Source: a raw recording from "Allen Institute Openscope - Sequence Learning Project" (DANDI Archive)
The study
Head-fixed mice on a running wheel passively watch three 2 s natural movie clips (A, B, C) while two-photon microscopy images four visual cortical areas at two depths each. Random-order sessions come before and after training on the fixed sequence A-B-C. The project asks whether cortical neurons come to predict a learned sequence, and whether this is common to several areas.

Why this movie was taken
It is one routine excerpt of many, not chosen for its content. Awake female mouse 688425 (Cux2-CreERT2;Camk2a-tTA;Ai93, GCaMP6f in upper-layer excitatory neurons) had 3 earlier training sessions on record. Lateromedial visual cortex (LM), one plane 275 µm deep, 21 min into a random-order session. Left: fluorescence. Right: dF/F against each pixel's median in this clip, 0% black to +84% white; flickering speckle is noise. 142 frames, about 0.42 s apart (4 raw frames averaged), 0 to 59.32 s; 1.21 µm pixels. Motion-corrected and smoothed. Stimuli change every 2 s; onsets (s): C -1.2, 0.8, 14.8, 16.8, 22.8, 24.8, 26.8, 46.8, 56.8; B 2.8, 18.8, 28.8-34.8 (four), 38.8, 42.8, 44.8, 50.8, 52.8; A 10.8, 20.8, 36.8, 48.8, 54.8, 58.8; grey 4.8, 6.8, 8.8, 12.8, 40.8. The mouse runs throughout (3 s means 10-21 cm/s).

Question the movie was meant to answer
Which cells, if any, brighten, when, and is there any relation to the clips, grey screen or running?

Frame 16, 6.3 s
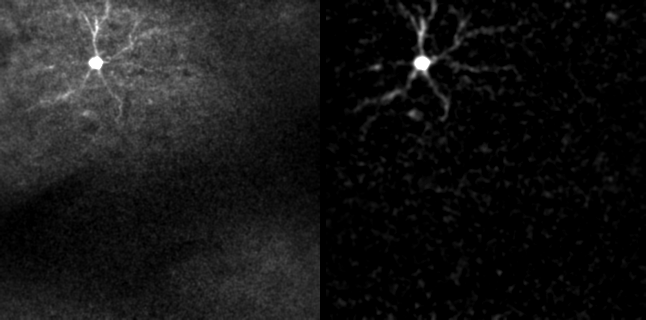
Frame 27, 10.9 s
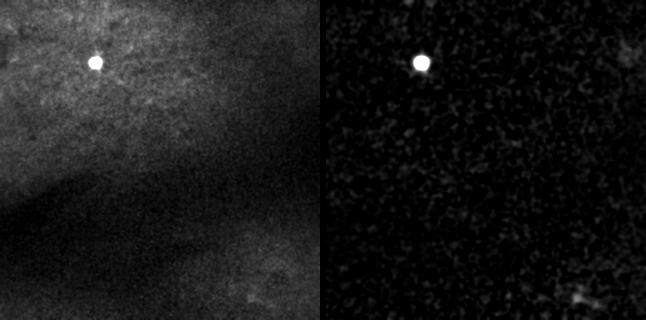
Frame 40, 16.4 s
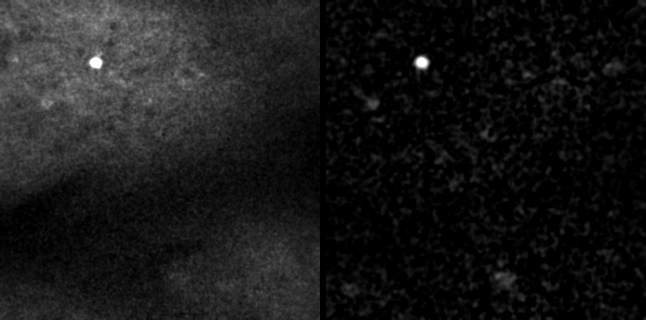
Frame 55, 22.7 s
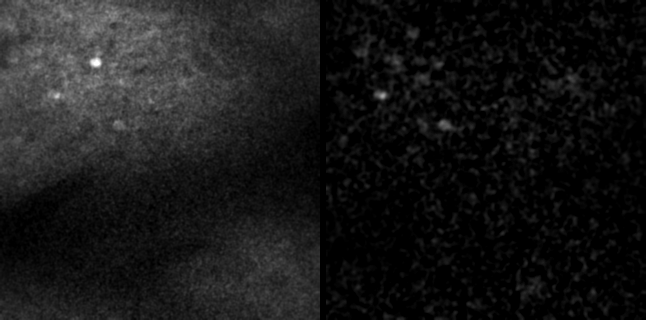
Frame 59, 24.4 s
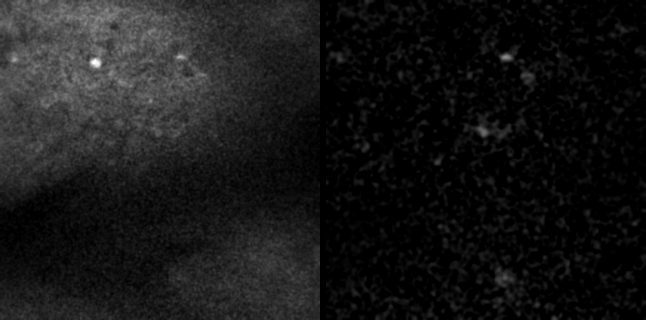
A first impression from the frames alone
The strong late-C cell's response depends on the preceding stimulus: misses after A, grows over repeated C, strong after B. Sorted by predecessor, the nine C showings look ordered. C after A (22.8 and 56.8 s): no response both times. C after C: response every time (2.5, 18.5, 26.1, 28.2 s). C after grey (14.8 s): weak at 16.4 s. C after B (46.8 s): among its strongest responses, at 48.4 s, with a dendrite lit. The remaining miss, in the C that began at -1.2 s, has a predecessor outside the clip. Within runs it grows, weak at 16.4 then strong at 18.5 s, and absent at 24.4 then weak at 26.1 then clear at 28.2 s, opposite to simple adaptation. B to C is a trained transition and A to C skips a step, so this is the pattern a learned-sequence effect could give. It could equally be chance, brain state or slow facilitation: n is 1 or 2 per transition and the sort is post hoc.

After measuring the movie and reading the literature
One neuron's patchy response to a repeated clip
One visual-cortex neuron fired near the end of movie clip C on six of nine showings; both showings after clip A drew no response, but two such showings are too few to separate an effect of the preceding clip from hit-and-miss firing.

The decisive test cannot be run here: many C showings per predecessor across the session, with gaze and running. What follows rests on one cell and one minute.

The neuron is real and the first reader's table is right. Its calcium signal rises 1.3-1.7 s into clip C, on six of nine showings: 4 of 4 after another C (20-71%), 1 of 1 after grey (19%), 1 of 1 after B (81%), 0 of 2 after A (4 and 5%), and none where the predecessor is unknown (6%). It is C-locked under a strict test, 5 of 8 C against 0 of 21 other stimuli. Motion is under 0.3 px and six other ROIs light up in each post-A C; sharpness is normal at one post-A miss and lower at the other.

Whether A causes the misses is undecided. Random misses would both follow A once in 28; the rank test gives p=0.029, raw amplitude 0.10, log amplitude 0.012, none corrected for choosing this cell and this sort. One of ten strictly C-locked ROIs passes p<0.05. Only three other such cells had any C after A, and none shows the effect. Pooled, they hit 3 of 6 after A, while all other strictly locked cells hit 52 of 65 after other stimuli, a hint in favour that mixes cells and movies.

The best explanation is variable, hit-and-miss firing, as published for V1 movie responses (PMC8397750). One result counts against it: in the same mouse and session, 5 of 6 strictly C-locked ROIs 100 µm higher answered at least 6 of 7 showings. My earlier failure fractions came from a lenient list and are inflated.

Growth within runs appears in 3 of 3 runs (chance 1/24) and resembles known sensitising cells (PMC8873261). But the largest response was to a lone C, and amplitude does not follow time since last C. The learned-sequence reading rests on one C after B, and C after C, never trained, succeeded 4 of 4. Trained-grating work found no significant substitution errors (PMC10849505); another study found higher gain to unexpected stimuli (PMC9981605).

The location was probably found again a week earlier, before training, silent in all nine C showings, while 22 of 41 matched locations were active. Training, drift or standing still could each explain that.

Averaging and baseline cannot create a sort by predecessor; the short excerpt can. The record reports no such result and no paper is attached. Seen: an ordered table in one cell. Untested: its cause.

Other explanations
1. Preceding-stimulus effect without learning, e.g. suppression by A (about 12%). FOR: 0 of 2 after A against 6 of 6; pooled hint above. AGAINST: n=2; the weakest after C (20%) equals after grey (19%); of three other testable cells none shows an effect (p 0.97, 0.32, 0.99).
2. Slow facilitation over repeated C (about 10%). FOR: each run of C rises (6 to 36; 19 to 71; 4 to 20 to 32%), chance 1/24. Sensitising cells are known (PMC8873261). AGAINST: the largest response (81%) was a lone C; amplitude does not follow time since last C (rho -0.13, p 0.76).
3. Gaze, arousal or running (about 7%). Running does not track amplitude (rho -0.08). Gaze and pupil are not available: untested.
4. Learned A-B-C effect (about 4%). FOR: C after B is largest, n=1. AGAINST: C to C was never a trained step, yet answered 4 of 4; no usable pre-training comparison.
5. Focus, motion or display artefact (about 2%). Against: shift at most 0.3 px, other cells active. The lower sharpness at one post-A miss is the only point for it.
Processing: four-frame averaging (0.42 s) could lower a single-spike peak but would not sort by predecessor; a median baseline and fixed contrast do not either, and saturation touches only frames 45 and 116. The excerpt itself could: one minute with 1, 1, 2 and 4 showings per predecessor easily yields an ordered table.

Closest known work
Nearest: PMC8397750 (passages opened): V1 layer 2/3, repeated natural movie, GCaMP6s. Same: brief, precisely timed, stochastic episodes with variable gain. Differs: V1, fluctuation compared across weeks, no sorting by preceding clip. What would be left as new is gating by the preceding clip in LM, which is not shown here.
PMC8873261 (passages opened): V1 pyramidal cells that depress or sensitise over seconds. Same: some cells grow with continued stimulation. Differs: 10 s gratings, growth within one stimulus.
PMC10849505 (passages opened): trained grating sequences in V1 layer 2/3; no significant substitution prediction errors, elevated activity on omission. Same question of order; differs in area, stimuli and 250 ms elements.
PMC9981605 (passages opened): unexpected gratings evoke higher gain in V1, the opposite direction to 'stronger after the trained predecessor'.
PMC8397766 (abstract only): movie responses drift across sessions, which could explain a silent matched cell a week earlier.

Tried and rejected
Focus or drift on missed trials: not supported.
Running speed and time since last C: no relation.
Field-wide silence after A: rejected; six ROIs above z 6 in each post-A C.
My first claim that misses are the norm: withdrawn as a general statement after a strict list (corrected Fisher p<0.01) left 2, 6, 1, 0, 0 and 1 cells in the six movies, most of them reliable in the LM 175 µm movie. Two of its six ROIs lie close together and may not be separate cells.
Pre-training check: the LM 275 µm field of the same mouse registers at cc 0.70-0.75. A 40 µm patch round the cell matches best at the expected shift; smaller patches match better elsewhere, so identity is likely, not certain. Trace there: z at most 1.9 in all nine late-C windows, at most 3.0 in the whole movie with the mask moved by up to 4 px; as a positive control 22 of 41 matched locations exceeded z 6. The mouse stood still there and ran here, so nothing about learning follows.

